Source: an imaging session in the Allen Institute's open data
# VIP cells follow a film scene by scene when the mouse moves, and only faintly when it rests

VIP interneurons in visual cortex are best known for becoming active when a mouse runs. The mouse in this session ran almost without a break for 35 minutes, covering about 640 m, and then stopped. It stopped near the end of the thirteenth of twenty showings of one film, so the same cells saw the same pictures many times in each state.

During the run the VIP cells behaved like precise visual neurons. Half a second of their joint activity identified the moment in the film, to within a second, 95% of the time, while running speed explained none of their fluctuation. Some scenes held them close to their resting level even at 30 cm/s. When the mouse stopped, the film response shrank to about a seventh of its size, and short, slow walks brought it back. Strong activity in these cells usually came with both a moving animal and the right scene. The clearest exception was the very first clip of the session, which drove them hard while the mouse sat still.

## The circuit and the experiment

VIP cells are inhibitory neurons named for the vasoactive intestinal peptide they make. Other work has shown that they mainly inhibit somatostatin interneurons, which inhibit pyramidal cells and also inhibit VIP cells in return. Active VIP cells can therefore release pyramidal cells from inhibition. Acetylcholine is thought to help recruit them during locomotion, and they respond to running even in darkness (Pakan et al., 2016, eLife).

Here a five-month-old male mouse carried the calcium indicator GCaMP6f in its VIP cells. Eight planes in one 400 µm wide patch of primary visual cortex, from 66 to 375 µm deep, were imaged about 9.5 times a second. The mouse was head-fixed on a running disc and had no task or reward. Over 76 minutes it saw 55 film clips once each, with twenty consecutive showings of an 81-second film in the middle. Whether it had seen any of them on earlier days is unknown. The pictures themselves were not available, so scenes are named by their time in the film. No pupil or eye measurements were available either.

The planes held 104 distinct cell bodies with clear activity, 83 of them at 200 µm or shallower. The focus drifted during the session, so comparisons of response size use the 59 cells whose baseline brightness changed by less than about a quarter between the running and still showings. Brightness means a cell's fluorescence above the surrounding tissue, an indirect measure of firing. Baseline is its level in its quietest moments, somewhat below its average in a still mouse. "Running" refers to showings 4 to 13, and "still" to the motionless parts of showings 14 to 20.

## In a running mouse, the cells follow the film and ignore speed

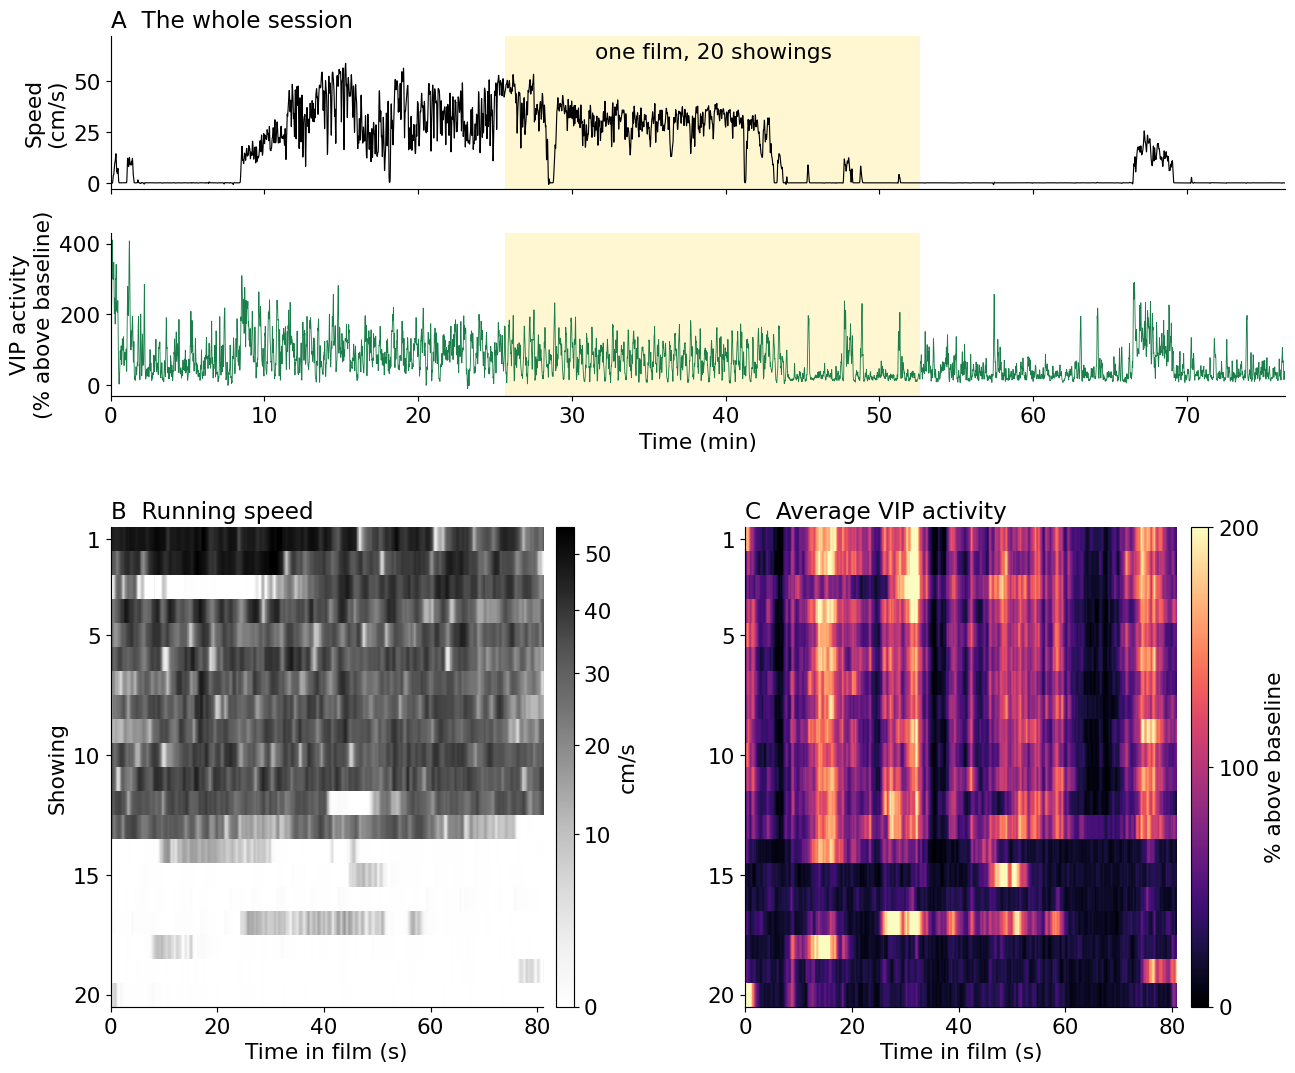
The vertical stripes in panel C are the VIP population rising and falling at the same moments on every showing. They end where the running in panel B ends. Two running showings gave population time courses that correlated at 0.85 on average. For single cells this repeatability had a median of 0.57 and reached 0.83. All 104 cells were more repeatable than time-shifted versions of their own activity.

Time in the film predicted 81% of the variance in population activity on a held-out running showing, and 48% for the median cell. Speed predicted none. For a given scene, activity was nearly the same below 20 cm/s as above 40 cm/s. The mouse's pace did follow the film slightly, with a repeatability of 0.11, but its average speed profile was unrelated to the VIP profile (correlation 0.05). Stray screen light is an unlikely cause, since nearby patches without clear cellular signal, measured in the same way, had a repeatability of 0.01.

The likely explanation is that the input signalling locomotion is already near its full effect at a walk. Once that input is steady, the remaining variation would come from the visual circuit. Eye movements or pupil changes provoked by the film could contribute, and could not be checked.

## Running enlarges the response to some scenes and adds little to others

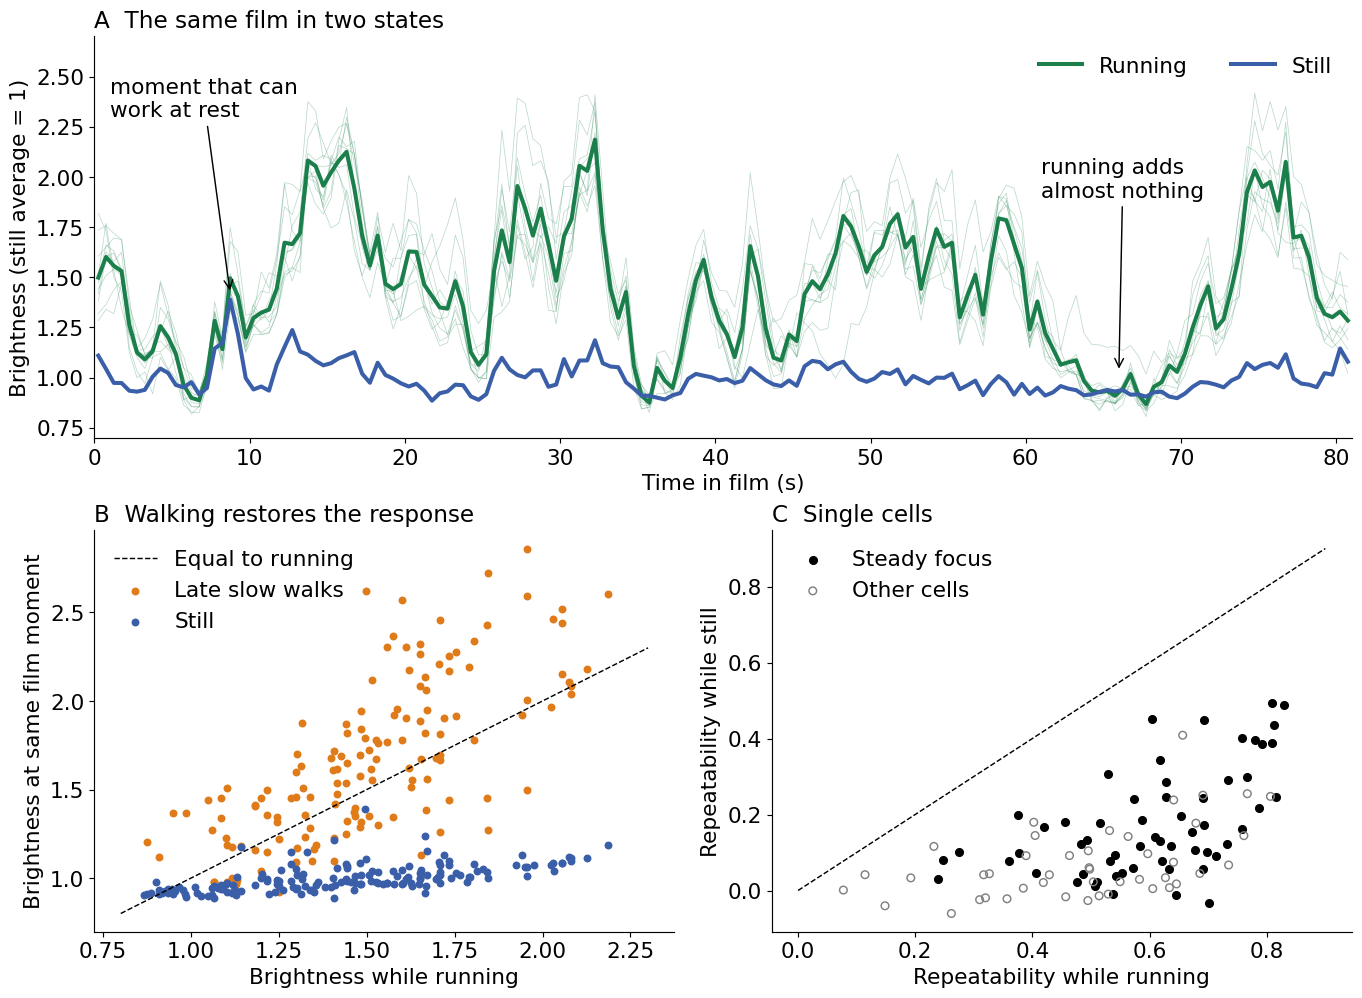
If running simply added a fixed amount of activity, the green curve in panel A would be the blue curve shifted upward. Instead the two nearly touch at the troughs and separate at the peaks. In the most effective 15% of the film, chosen from the first two showings, the cells were 1.78 times as bright running as still. In the least effective 15% they were 1.05 times as bright, although the mouse ran just as fast. Between 62 and 70 seconds, a mouse running at 29 cm/s had VIP cells only slightly brighter than those of a mouse sitting still.

The figure for the troughs is a low estimate, because choosing cells with similar baselines in the two states pulls it towards 1. Twenty cells chosen for steady focus using only still periods gave 1.92 at the peaks and 1.13 at the troughs. Among all 104, comparing the last three running showings with the first three still ones to limit drift, the median cell gave 1.9 and 1.2. Running therefore probably adds 10 to 20% even in the poorest scenes, but most of its effect depends on the scene.

Stillness left a faint copy of the response. The swing from worst to best scenes fell to 15% of its running size, and the still and running time courses correlated at about 0.6. Median repeatability fell from 0.62 to 0.13. It fell in all 59 steadily focused cells (panel C), although 37 still followed the film detectably.

This fits earlier work with gratings. VIP cells respond to low-contrast, front-to-back motion, much more strongly during running, and are suppressed by other directions and contrasts (Millman et al., 2020, eLife). It fits less well with the finding that their running response is similar in darkness and during gratings (Pakan et al., 2016). A reasonable guess is that movement brings the cells close to firing threshold, while certain scenes recruit enough inhibition, perhaps from somatostatin cells, to cancel most of that push. Because VIP cells in other studies respond to running even in darkness, active suppression is more plausible than mere lack of visual input. This session had no sustained blank screen to test it. The indicator also under-reports low firing rates, which could exaggerate the difference between states.

## A slow walk restores the whole response

The still showings came last, so the cells might simply have tired of the film or slipped out of focus. The mouse supplied the control by taking several short walks during those showings, totalling 73 seconds at an average of 8 cm/s. They appear as bright islands in the lower rows of the first figure.

During the walks the cells averaged 1.66 times their still brightness. The same moments of the film had given 1.50 during the fast run and 1.02 during stillness. The walking response also had the old shape, correlating at 0.72 with the running response (panel B above). A little over a quarter of the speed gave about the same activity. Habituation and drift alone cannot explain the loss of a response that comes back within seconds.

The reverse also happened. The mouse paused during the third and twelfth showings, and both times activity fell below that of all eight intervening showings at the same scenes, though only narrowly the second time. In the longer first pause, which coincided with a jump in focus, it was 57% above baseline, against 89 to 122% while running and 28% in the later, settled stillness. A pause within a run thus seemed to leave the cells partly on, perhaps because the animal stayed aroused.

## The cells do not need the mouse to go anywhere

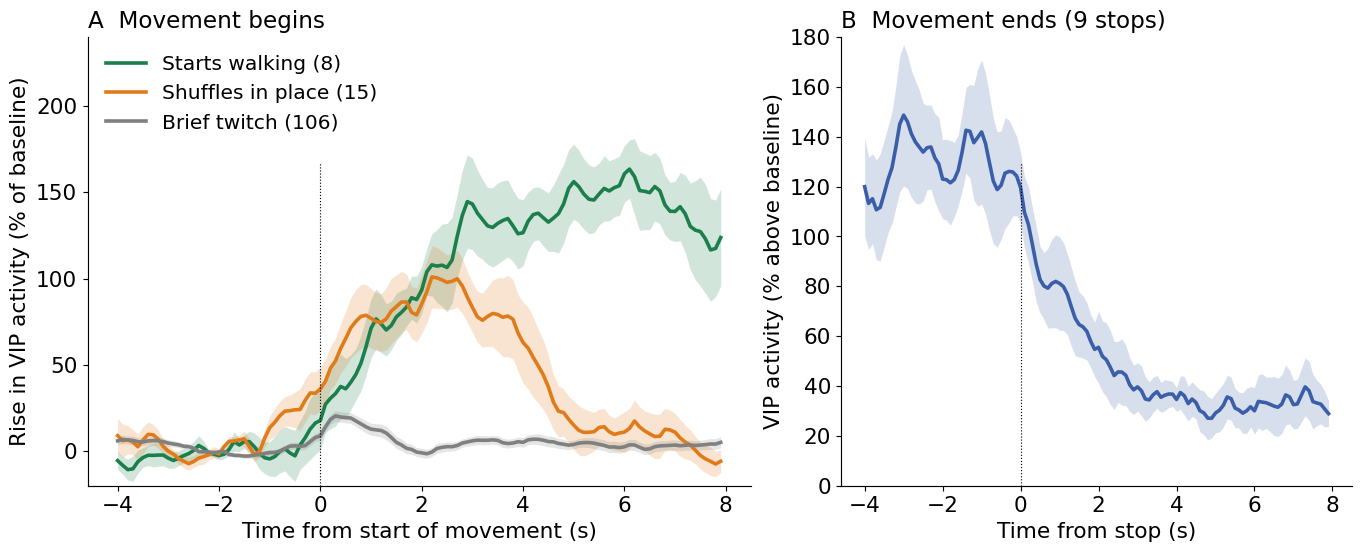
Across the session, the mouse sometimes rocked the disc back and forth for a few seconds without advancing. Fifteen such shuffles lasted a median of 3.4 seconds, with a median net travel of 0.6 cm. They typically raised VIP activity, though by very different amounts. Over the first four seconds the rise averaged 79% of baseline brightness, close to the 91% seen at eight real starts of walking. Twitches shorter than a second, of which there were 106, gave only 8%. A bright but inactive cell body changed by only about 1% during all three kinds of movement, which argues against tissue motion as the cause.

The change of state took seconds. After walking began, activity reached half its peak in one to two seconds. After nine stops it fell halfway in roughly a second and had nearly settled by 3 seconds. These times include the lag of the indicator. Shading in the figure shows the standard error.

The cells therefore seem to receive a signal of sustained movement, or of the arousal that goes with it, that carries little information about distance or speed. Cholinergic input is a natural candidate, but it was not measured.

## The population carries much more than one shared signal

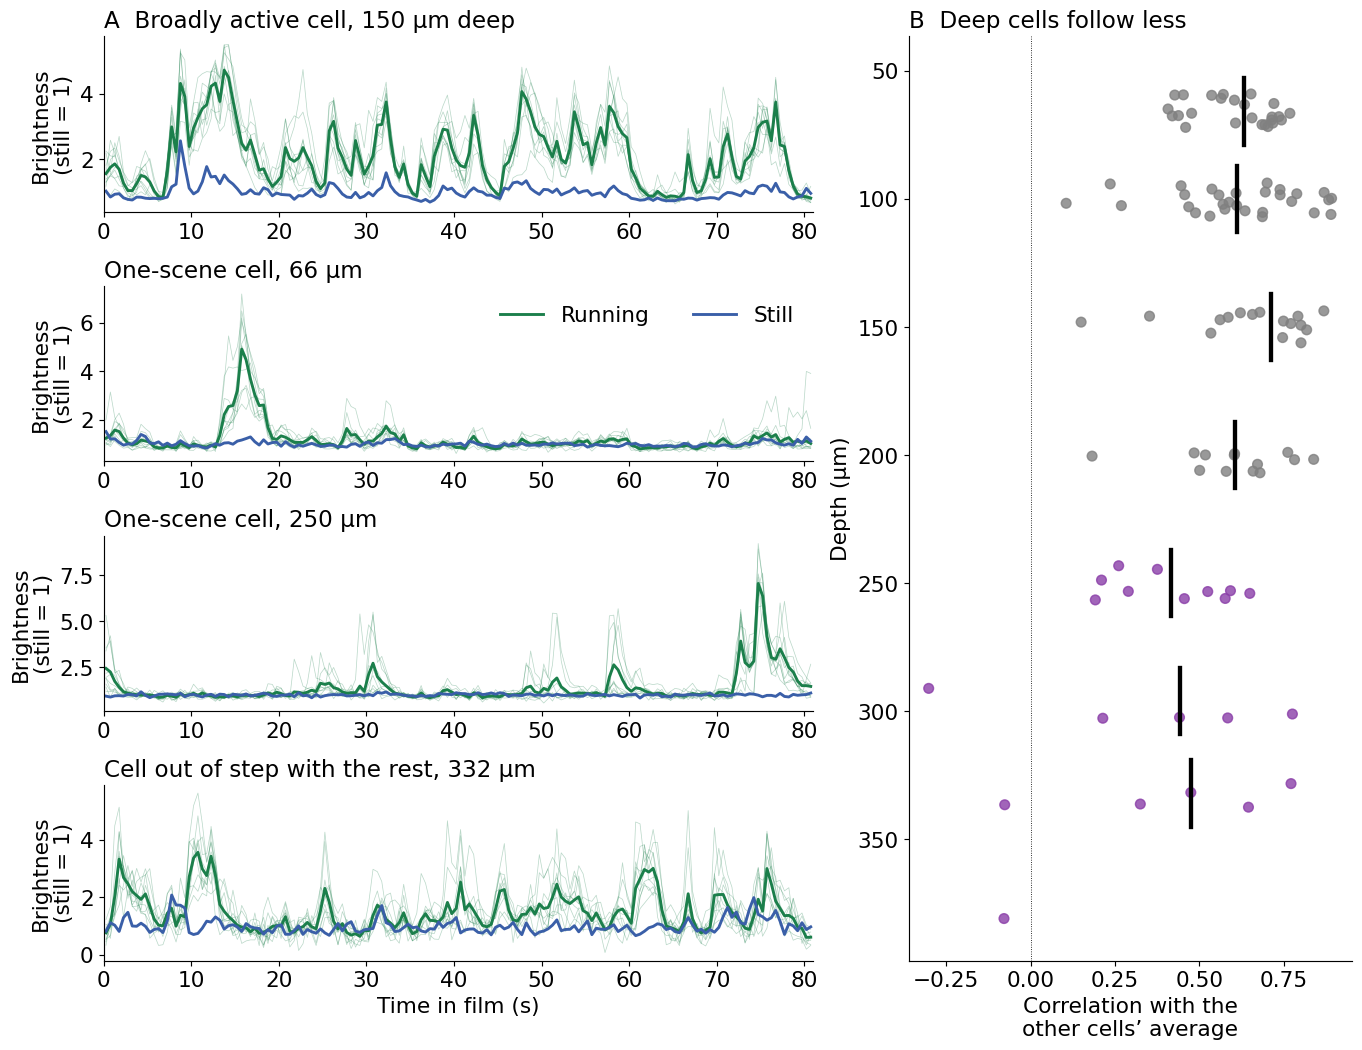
VIP cells are often pictured as acting in unison, and in part these did. One shared time course accounted for 42% of their repeatable film response. But it took nine independent patterns to account for 80%.

Some cells were active through much of the film and others picked out one scene (panel A, with single running showings as thin lines). The median cell spent 10 of the 81 seconds above half its peak response. The broadest tenth spent more than 22 seconds there, and 21 cells spent 5 seconds or less. The selective cells depended on movement too. One at 250 µm reached four to nine times its still brightness near the 75-second mark on each of the first thirteen showings, and did not respond on any of the last seven. One at 66 µm answered a scene at 16 seconds. It nearly missed that scene when the mouse paused in the third showing, and reached seven times its still brightness when the mouse happened to walk through it in the eighteenth.

These differences made the population informative. The pattern across 104 cells placed a held-out half second within one second of its true position in the film 95% of the time, where chance is 3%. The population average alone managed 9%. The same running patterns identified 55% of moments during the late walks and 11% during stillness. Patterns taken from stillness itself raised that only to 21%.

Each VIP cell probably samples its own set of tuned excitatory neurons on top of a common drive. If their outputs are similarly specific, different scenes would release different parts of the local circuit from inhibition. That consequence is a guess, since no target cells were recorded.

## Deeper cells follow the crowd less closely

Cells at 200 µm or shallower followed the average film response of the other cells with a median correlation of 0.64. For the 21 cells at 250 µm or deeper it was 0.44 (panel B, with bars at the medians). Eight of those 21 fell below 0.3, against five of the 83 shallow cells. Noisier imaging at depth does not account for this, because the gap remained among only the most reliable cells, at 0.68 against 0.50. Nor did the deep cells form a tight group of their own. Pairs of them correlated at 0.26 on average, against 0.39 for shallow pairs.

Three deep cells did not follow the average at all. One, at 296 µm, ran against it and gave its largest response at 35 seconds, just as the rest of the population fell to one of its lowest points. Sideways distance mattered only modestly. Shallow pairs 25 to 75 µm apart had film responses correlated at 0.43, and pairs more than 250 µm apart at 0.35.

Deep VIP cells may receive different input, nearer to layer 4, or may belong to other subtypes. The second idea has a difficulty: a study matching activity to gene expression in the upper layers found that fine interneuron subtypes differed in state modulation but not detectably in visual responses (Bugeon et al., 2022, Nature). The deep sample here is also small.

## Repetition matters far less than state

VIP cells are driven by novel images and suppressed by images made familiar over days of training (Garrett et al., 2020, eLife). A quarter of an hour of repetition produced no such reversal. The population response to the first showing correlated at 0.94 with the later running average. Its mean size slipped from 86% above baseline in the first two showings to 72% in the tenth and eleventh, and fell in 47 of 59 cells.

Even that decline may not be memory for the film, because activity was already falling during the clips shown only once. It stood at 168% above baseline in the first minute of the long run and 94% in the five minutes before the repeated film. A fresh bout of walking near the end of the session brought it back to 154%. The clips differed, but the pattern suggests a drive that is strongest when movement begins and wanes as it continues.

Activity at rest does hint at a role for novelty. In the still mouse, it rose from 24% above baseline during the last showings to 42% in the six minutes after new clips resumed, and then settled near 32%. In motionless periods before the long run it had been about 50%. Different picture content or changing alertness would explain this equally well. Either way, the still showings caught the cells at their quietest, and the contrast with running might be smaller in a fresh, alert mouse.

## The cells can respond strongly without movement

One of the largest responses of the session began with the disc at rest. When the first clip came on, the population rose within a second and averaged about 220% above baseline over five seconds, more than in the first minute of the long run. It is the first spike in panel A of the first figure. Of the 104 cells, 86 brightened by more than a quarter, while the inactive cell body did not brighten. The disc stirred only after six seconds, and the mouse then began to walk. This happened once, but it shows that locomotion is not required. The sudden start of the pictures may have aroused the animal, recruiting the same input that usually accompanies movement.

A smaller, erratic exception came just before 9 seconds into the repeated film, the peak of the blue curve in the second figure. Running gave 1.49 times still brightness at this moment. Of the six late showings in which the mouse was not walking then, four gave only 1.0 to 1.2. The last two gave full responses (1.51 and 1.65), one of them about seven seconds after a walk. The same scene could thus succeed or fail in a resting mouse, perhaps depending on its alertness.

Only cells with clear calcium transients were counted, so the share of VIP cells that stay silent is unknown. At least four further objects of cell-body size showed slow changes in brightness but no clear transients, and barely followed the film (repeatability 0.01 to 0.09). One had a higher resting brightness than any active cell, so it may have been unhealthy. Among the active, steadily focused cells, about a third showed no detectable film response while the mouse sat still, and every one of them followed the film when it ran.

